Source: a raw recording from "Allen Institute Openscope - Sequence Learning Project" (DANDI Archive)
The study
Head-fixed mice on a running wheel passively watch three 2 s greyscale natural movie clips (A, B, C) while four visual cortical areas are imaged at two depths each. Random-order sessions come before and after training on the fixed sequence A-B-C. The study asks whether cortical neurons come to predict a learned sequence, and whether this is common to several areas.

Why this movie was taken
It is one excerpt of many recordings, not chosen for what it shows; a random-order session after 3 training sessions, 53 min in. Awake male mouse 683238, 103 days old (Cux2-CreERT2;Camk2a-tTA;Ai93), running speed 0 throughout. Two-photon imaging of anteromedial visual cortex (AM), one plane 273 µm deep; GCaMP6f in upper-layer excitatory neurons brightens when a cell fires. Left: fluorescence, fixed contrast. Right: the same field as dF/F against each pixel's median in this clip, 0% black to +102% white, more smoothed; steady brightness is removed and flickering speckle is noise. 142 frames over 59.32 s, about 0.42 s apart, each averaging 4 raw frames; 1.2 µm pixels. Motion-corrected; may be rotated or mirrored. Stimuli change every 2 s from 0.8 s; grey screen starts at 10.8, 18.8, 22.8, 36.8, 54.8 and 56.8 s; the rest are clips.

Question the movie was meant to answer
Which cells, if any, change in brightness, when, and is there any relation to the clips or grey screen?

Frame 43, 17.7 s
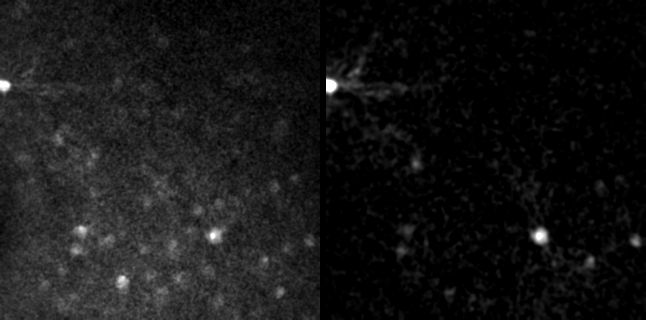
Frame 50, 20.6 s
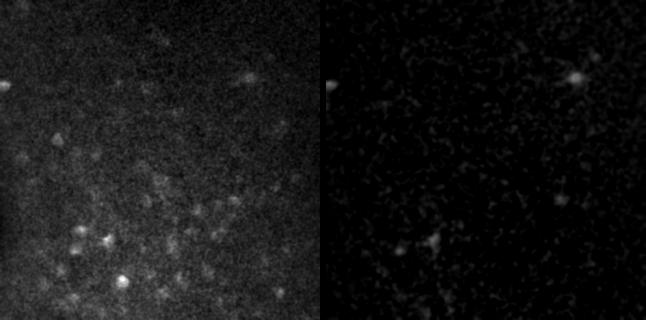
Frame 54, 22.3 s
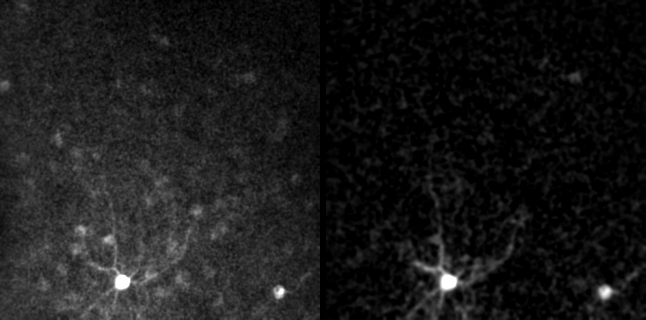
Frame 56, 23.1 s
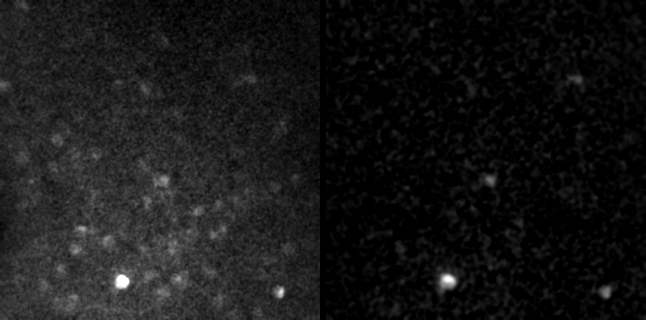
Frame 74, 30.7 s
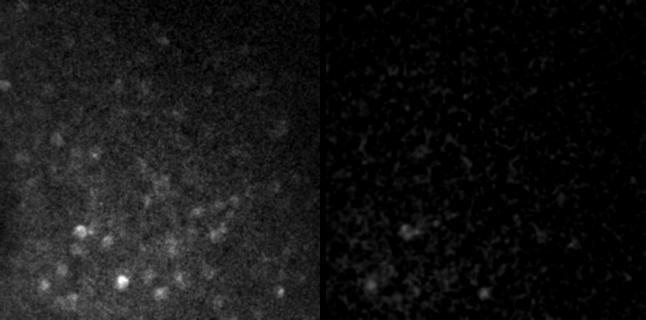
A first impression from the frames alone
An AM neuron selective for one moment of clip C, failing in some trials. Seen: strong rises at 15.6, 27.3 and 53.4 s, about 0.5-0.8 s into clip C. There is only a trace in one other C presentation, nothing in another, and no rise in A, B or grey. The summary reports that it also fired mainly in clip C a day earlier and five days later. Known: movie episodes in visual cortex can keep their timing while their gain varies. Inference: near all-or-none failures with fixed timing suggest thresholded input or a gating state.

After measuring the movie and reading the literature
A brain cell answers one movie moment, unreliably
One nerve cell in a mouse's higher visual cortex lights up about half a second into one particular film clip, in recordings spread over six days, but it does so strongly on only 7 of 21 showings of that clip and gives a faint response or none on the rest.

First, what could not be tested. Gaze, pupil and the remaining C trials of each session are not in these files, so the cause of the failures is unknown. The count is one cell in one mouse.

In upper layers of the higher visual area AM, one small soma near the field edge stays dark through most of a minute of clips and grey screens and brightens three times, first visible 0.55-0.77 s into clip C at 15.6, 27.3 and 53.4 s. Two further C showings give nothing distinguishable from background, and no A, B or grey showing starts a response. The first reader saw this correctly. Its C preference survives selection from 157 sites (p 0.004). Focus was steady and the signal sits on the soma.

The same cell was found the day before, during training, and five days later. Large responses there occur in 4 of 16 C trials and 0 of 38 others (p 0.006); over all three excerpts, 7 of 21 against 0 of 66. Counting events by onset instead, 8 of 9 fall in C; the exception lies at an A/B boundary in the training excerpt, and a lower threshold adds one weak event in A. Fitted onsets lie 0.28-0.66 s into C, with 0.42 s frames.

The proposed threshold or gate remains open. Large and small responses are separated by a gap, which favours it. In the training excerpt four C trials carry small responses above all non-C trials, which goes against strict all-or-none failure, but that evidence is marginal (p 0.04, region-dependent) and absent in the other two excerpts. The indicator itself exaggerates bursts over few spikes (PMC8285106), and frame averaging may hide the smallest responses. Other cells are about equally active on successes and failures, so no field-wide gate is visible. Running was zero. Large responses follow B in 5 of 14 and A in 2 of 5 trials, which shows no effect of trained order but is too few to exclude one.

Nothing points to prediction of C: the cell fires after C starts, also in random order, and is weak or absent in 7 of 9 fixed-sequence trials. Training effects on it are untested.

This is a new case of a known kind. V1 neurons answer natural movies with sparse episodes fixed in time and unstable in gain (PMC8397750); many Allen cells respond strongly on only some trials (PMC8114876); AM-PM neurons are tuned to movie segments (PMC10619982). What is left as new is the instance. Other one-clip cells, many unreliable, appear in these movies. No paper on this dataset was found.

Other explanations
These causes of variability can coexist with the main reading and with each other.

1. Threshold or internal gating (reader's view), about 0.3, not testable here. For: amplitude gap. Against: weak graded responses in one movie. A field-wide gate gets no support: other sites active during C number 4, 3, 7 on successes and 3, 3 on failures in the main movie, 3, 7 and 0-8 in rec_16014872, 6, 3 and 2-7 in rec_16014904. With so few trials a partial gate is not excluded; a cell-specific one is untouched.

2. Gaze moving the feature off the receptive field, about 0.35. No eye data: cannot be run.

3. Arousal, about 0.2. No pupil data. Running was 0 throughout all three excerpts, so running does not explain failures.

4. Preceding clip, about 0.1. Large after B in 5/14, after A in 2/5, after C 0/1, after grey 0/1. No difference visible, but too few trials to exclude a modest effect.

5. Learned prediction of C, under 0.05. Responses begin after C starts, occur in random order, and are weak or absent in 7/9 trials of the fixed sequence. No pre-training recording was opened, so an effect of training on the cell is untested.

6. Adaptation, about 0.1. Against: the last C trial of the main movie, after C at 48.8 s, is the largest. Not tested formally.

7. Focus, motion, bleed-through or chance picking, under 0.03.

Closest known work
Nearest: PMC8397750 (opened by passages). Mouse V1 layer 2/3 neurons answer a repeated natural movie with sparse episodes, precise in time across weeks and unstable in gain. Same: fixed moment, variable size, same cell over days. Differs: V1, no trained A-B-C sequence, emphasis on weeks rather than single-trial failures. Left as new: only the instance, one AM cell over six days with clips in random and trained order.

PMC8397766 (opened by passages): V1 movie responses gain and lose individual peaks over weeks; response gain correlates with pupil size (r 0.31 for the movie). Differs: V1, drift across sessions.

PMC8114876 (opened): in Allen Brain Observatory cells, the text on Fig. 2G-I says many neurons give large changes on only some trials. Same failures; differs: gratings. Figure not seen.

PMC8285106 (opened): GCaMP6f imaging sparsifies responses and supralinearly amplifies bursts.

PMC10619982 (opened by passages): movie-fields in LGN, V1, AM-PM (97% of cells tuned) and hippocampus, by electrophysiology. Same: AM-PM tuning to movie segments; differs: spikes, different movie.

PMC7018721 (abstract only): sparse, variable populations reliably represent natural images in V1.

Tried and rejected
- Cannot be run: gaze, pupil, session-wide C trials, pre-training comparison.
- Best-of-all-sites test is not significant within each replicate (p 0.16, 0.22); the cell was chosen beforehand, with own p 0.0002 and 0.0056.
- First small-versus-other comparison (p 0.005) was biased by decay after large C trials; repeated without them, p 0.013 and mostly not significant movie by movie.
- Earlier statement that small responses refute 'all-or-none': withdrawn as too strong after a check.
- Field-wide gate: the mean of other sites and counts of active sites show no relation.
- Survey for other one-clip, one-phase cells: examples in rec_16014872, rec_16014904 and rec_16015182 (e.g. 5/10, 4/6, 6/10 trials, and one 5/5), none in rec_16015440. It counted some somata several times and favours large events; used for existence only.
- C at 58.8 s in rec_16014872 is cut off while rising (z 5.0); left out of trial counts, included in event counts.
- Processing: the display averages 4 raw frames, smooths and has 8-bit contrast set per movie. This blurs onset times and may hide very small responses, so some 'failures' may be small spikes. It cannot create clip-locked events in one soma. dF/F scaling was avoided by using the left panel. Amplitudes are not compared between movies. The excerpt limits trial numbers.

